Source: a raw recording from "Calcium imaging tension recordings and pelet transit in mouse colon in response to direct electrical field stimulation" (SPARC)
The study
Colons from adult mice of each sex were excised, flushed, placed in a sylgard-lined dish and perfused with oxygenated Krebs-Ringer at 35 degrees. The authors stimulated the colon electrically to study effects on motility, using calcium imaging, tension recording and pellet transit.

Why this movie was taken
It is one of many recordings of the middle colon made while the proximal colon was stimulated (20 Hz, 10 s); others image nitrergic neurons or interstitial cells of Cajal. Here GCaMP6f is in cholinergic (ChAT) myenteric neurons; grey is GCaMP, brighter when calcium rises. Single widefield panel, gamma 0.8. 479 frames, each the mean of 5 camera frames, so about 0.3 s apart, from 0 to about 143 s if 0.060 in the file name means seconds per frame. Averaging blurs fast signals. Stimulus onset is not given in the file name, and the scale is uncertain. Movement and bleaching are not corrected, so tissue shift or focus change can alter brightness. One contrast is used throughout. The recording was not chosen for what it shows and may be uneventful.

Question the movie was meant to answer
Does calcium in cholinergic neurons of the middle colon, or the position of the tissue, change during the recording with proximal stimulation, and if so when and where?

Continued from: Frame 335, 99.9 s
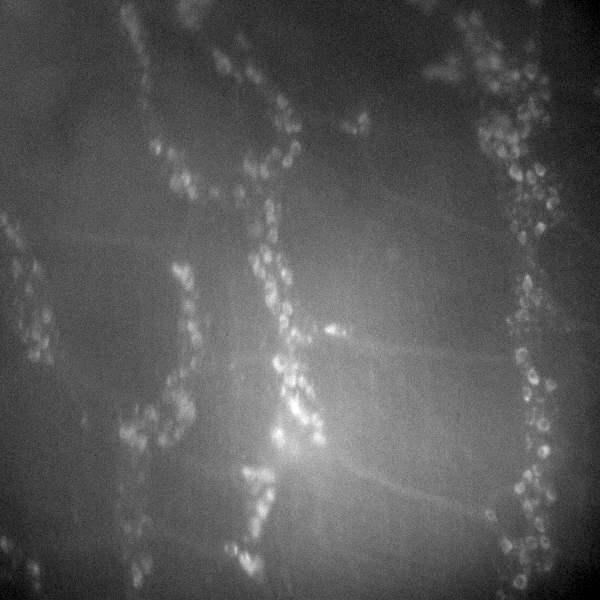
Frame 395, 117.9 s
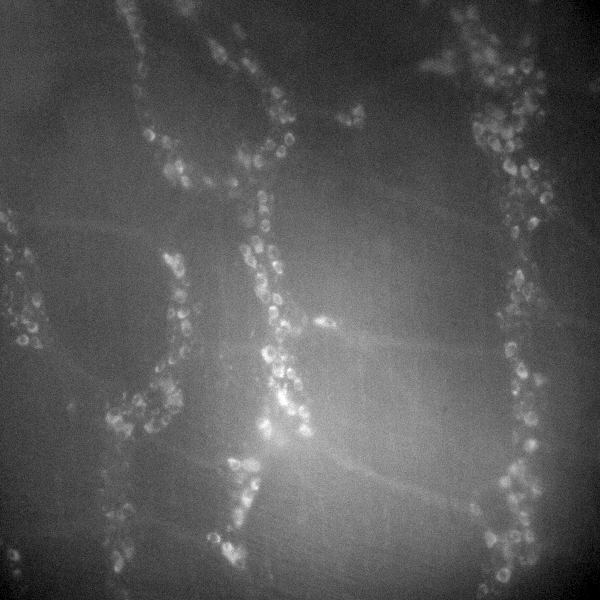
The middle colon's wall keeps rocking weakly and now twists slightly, without a large sustained jerk like the first four. The slide along the ganglia peaks at about 100.3 s, with the left rows going nearly twice as far as the right. It then reverses in all rows together, mostly by 102.9 s and fully by about 105.9 s, as expected if a brief uneven traction relaxes. The rows then shift slightly left by 108.9 s, right by 111.9 s, and left again between 114.9 and 117.9 s, by about 4-6% of the central-to-right gap.

Over the whole interval the lower ganglia end farther left than the upper ones, and the left rows slide farther along their length than the right, while row spacing barely changes. That pattern is a rotation of roughly one degree, so it favours the twist proposed at 99.9 s over local shortening. Uneven pull from contraction elsewhere probably causes it.

The elongated neuron and lower central chain stay bright. Rings sharpen on the left as lower right somata blur, so tilt explains those changes; no new widespread cholinergic calcium rise appears, though brief events could be missed.

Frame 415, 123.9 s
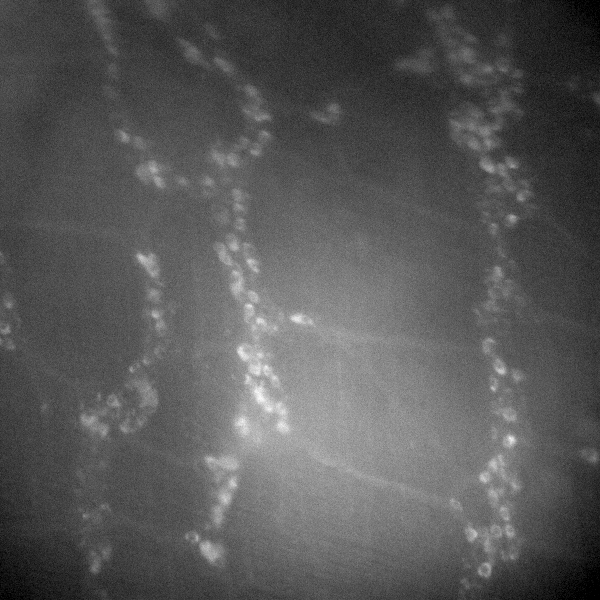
The middle colon's wall is jerked left along its probable long axis a fifth time, after only weaker excursions since about 77 s. The ganglia first ease slightly toward the right row by 120.9 s, then reverse slowly. Most of the travel comes between 123.0 and 123.9 s, leaving them about a tenth of the central-to-right gap left of their position at 117.9 s. This comes some 51 s after the fourth jerk began, so large jerks are irregularly spaced. The left rows travel slightly farther than the right, opening the gaps by a percent or two, and the upper right ganglia farther than the lower ones, undoing much of the recent twist. Contraction elsewhere probably pulls mainly from the left.

Left and upper somata soften by 123.0 s, before the fastest motion, while lower right rings sharpen, so the wall also tilts. The elongated neuron and lower central chain stay bright, and the neuron at the right edge was carried into view. One neuron in the leftmost ganglion flashes at about 119.7 s, a few seconds before the jerk, while its neighbours do not. Sporadic firing explains this best, and no coordinated cholinergic calcium rise visibly precedes the jerk.

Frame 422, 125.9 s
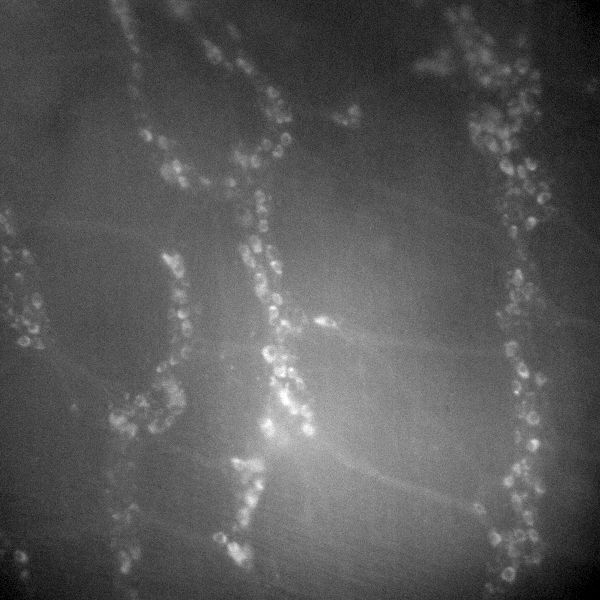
The middle colon's wall springs back from its fifth jerk almost at once, the most complete rapid recovery so far. The ganglia hardly move until 124.5 s, so the leftward pull had peaked by about 123.9 s. They then travel steadily back toward the right row, covering about a tenth of the central-to-right gap by 125.9 s and regaining roughly their position before the jerk. The left rows recover slightly farther than the right, closing the gaps by a percent or two, and the lower ganglia farther than the upper, so stretch is easing with mild shear. A brief contraction elsewhere that quickly relaxes, plus elastic recoil here, would explain this.

Rings sharpen in the left and upper ganglia as the wall returns in depth, and the leftmost ganglion is carried back into view. The elongated neuron and lower central chain stay bright, with no coordinated cholinergic calcium rise during the recoil. A purely mechanical return therefore fits, although brief firing could be missed.

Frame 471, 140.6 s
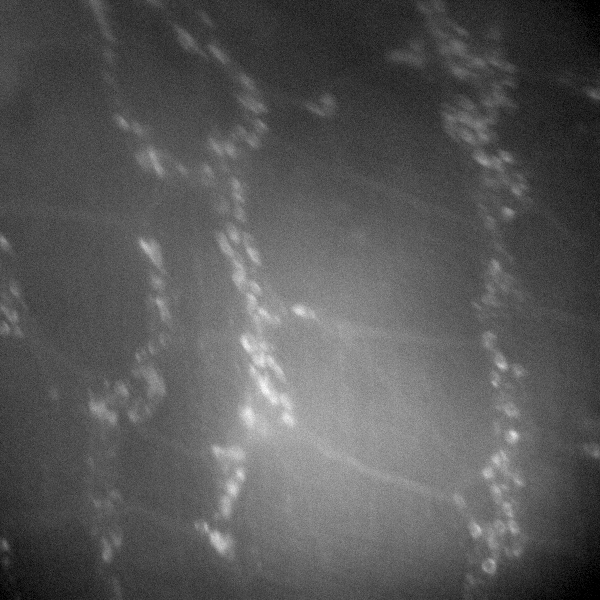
The middle colon's wall, after about 12 s of weak rocking, is jerked left a sixth time. The ganglia ease right by 128.3 s, left by 133.4 s and right again by 138.2 s, each shift only about 2-5% of the central-to-right gap and largest in the lower ganglia. By 140.6 s they have moved about 11% left and 5% along their own length, and diagonal soma streaks suggest they are still moving. The upper ganglia travel farther left than the lower ones, while the left rows slide farther lengthwise than the right. Row spacing changes little, so the wall is mostly carried and sheared, probably by contraction elsewhere.

This jerk follows the fifth by about 17 s, the spacing of the first two, so a slow rhythm may have persisted through weaker cycles.

The elongated neuron and lower central chain stay bright through the rocking, and their final dimming fits smear and defocus. One neuron in the upper left strand flashes at about 132.5 s without its neighbours, probably sporadic firing. No coordinated cholinergic calcium rise is visible by 138.2 s; neurons at the right edge were carried in.

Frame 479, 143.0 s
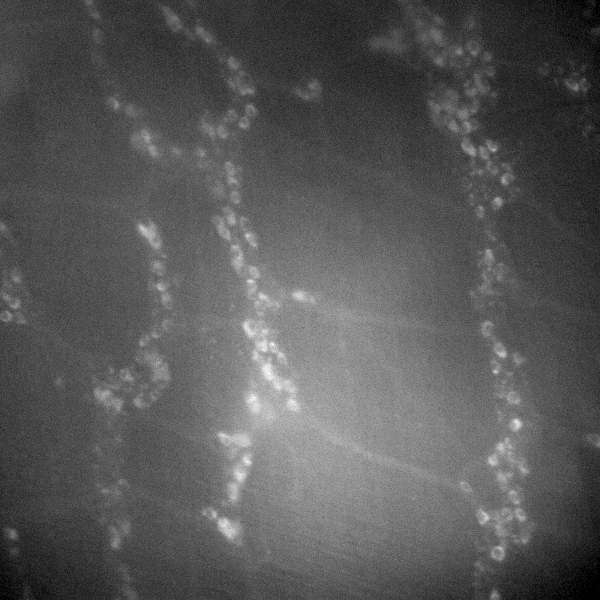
The middle colon's wall peaks in its sixth jerk and starts to relax unevenly as the recording ends. By 141.8 s the upper ganglia go about 5-8% of the central-to-right gap farther left and the lower ones only 1-2%, while all slide along their length. The lower and central ones then move back right by 142.7 s, whereas the upper ones remain mostly displaced. The row spacing changes by only a percent or two and the left rows slide slightly farther, so this is mainly shear with little shortening, as expected if a contraction elsewhere releases the wall unevenly.

Somatic rings sharpen from 140.9 s as motion slows, confirming that the earlier dimming was smear. Fine lines crossing the rows near the lower central chain are probably longitudinal muscle in focus, which supports the assumed long axis.

No coordinated cholinergic calcium rise accompanies the jerk. The recording thus shows one widespread activation, from about 37 to 50 s, which matches other recordings of this protocol and is probably the response to proximal stimulation, and one much larger movement straight after it. The smaller pulls began earlier and return afterwards, so they are probably spontaneous.

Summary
Cholinergic myenteric neurons excite colonic muscle and relay signals along the gut, and GCaMP6f reports their firing as somatic calcium. One neuron left of the central row dimmed within the first second, so the start was not fully quiescent. The wall was pulled left along its probable long axis at about 16.5, 33, 50.5, 72, 123.5 and 140 s, usually returning more slowly, with weaker rocking, shear and slight twist between pulls. In five pulls the segment was mostly carried, probably by contraction elsewhere. The third was far larger, about half the central-to-right gap, and near 54 s the ganglia also shortened lengthwise by about 10-13%, which fits brief local circular contraction.

From about 37.1 to 40 s, roughly a third of the resolved neurons, in the left, central and right rows, brightened together. Some faded and fired again, and nearly all returned to rest together at about 49.4-50.3 s, just before the third pull. No later widespread rise appeared, only single-neuron flashes at about 34-36, 83-86, 119.7 and 132.5 s. The lower central chain was already bright at 0.0 s and returned to that level, so its lasting brightness reflects indicator content or overlap, not sustained calcium.

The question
Yes. Cholinergic calcium rises across several ganglia from 37 to 50 s while the tissue is nearly still and in focus, sparing most of the curved cluster. Position changes repeatedly, most of all at 50.3-55 s. The wall ends on average close to its starting position along the long axis but displaced along the ganglia.

Proximal stimulation probably caused the calcium rise. Three other cholinergic recordings and one nitrergic recording of this protocol start their rise at 36.5-37.7 s, and in mouse middle colon such responses follow proximal stimulation within about a second (PMC11937701). Stimulation therefore probably began near 36-37 s, after the first two pulls. The third pull is probably evoked too: a jump at 49.5-51.5 s recurs in four of five comparison recordings, and contraction often follows just after stimulation stops (PMC11937701). The marked onset, the true frame interval and unstimulated controls would settle this.

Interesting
1. *The contraction waits until the neurons fall quiet.* Cholinergic neurons were active for about 12.5 s with little movement, and the wall jumped within a second of their silence. In another recording nitrergic neurons were active over the same period, so inhibition may hold the muscle until stimulation ends. Confidence is moderate for the order, low for the cause. Test by varying train length and blocking nitric oxide synthesis.

2. *Smaller pulls near 17 s apart.* The first two and last two are about 16-17 s apart, but 21 and 51 s gaps also occur, and the third pull is probably evoked. Interstitial cells of Cajal in a comparison recording oscillate about every 4 s, so their basic rhythm alone does not explain this. Confidence is low. Test with long tracking and tension recordings, with and without tetrodotoxin.

3. *Neighbours respond differently.* The elongated neuron flared, faded and flared again while most of the curved cluster barely changed and one neuron at its end more than doubled, suggesting different inputs or functional classes. Confidence is moderate for the difference, low for its cause. Test with ratiometric imaging, then immunolabel the same cells.

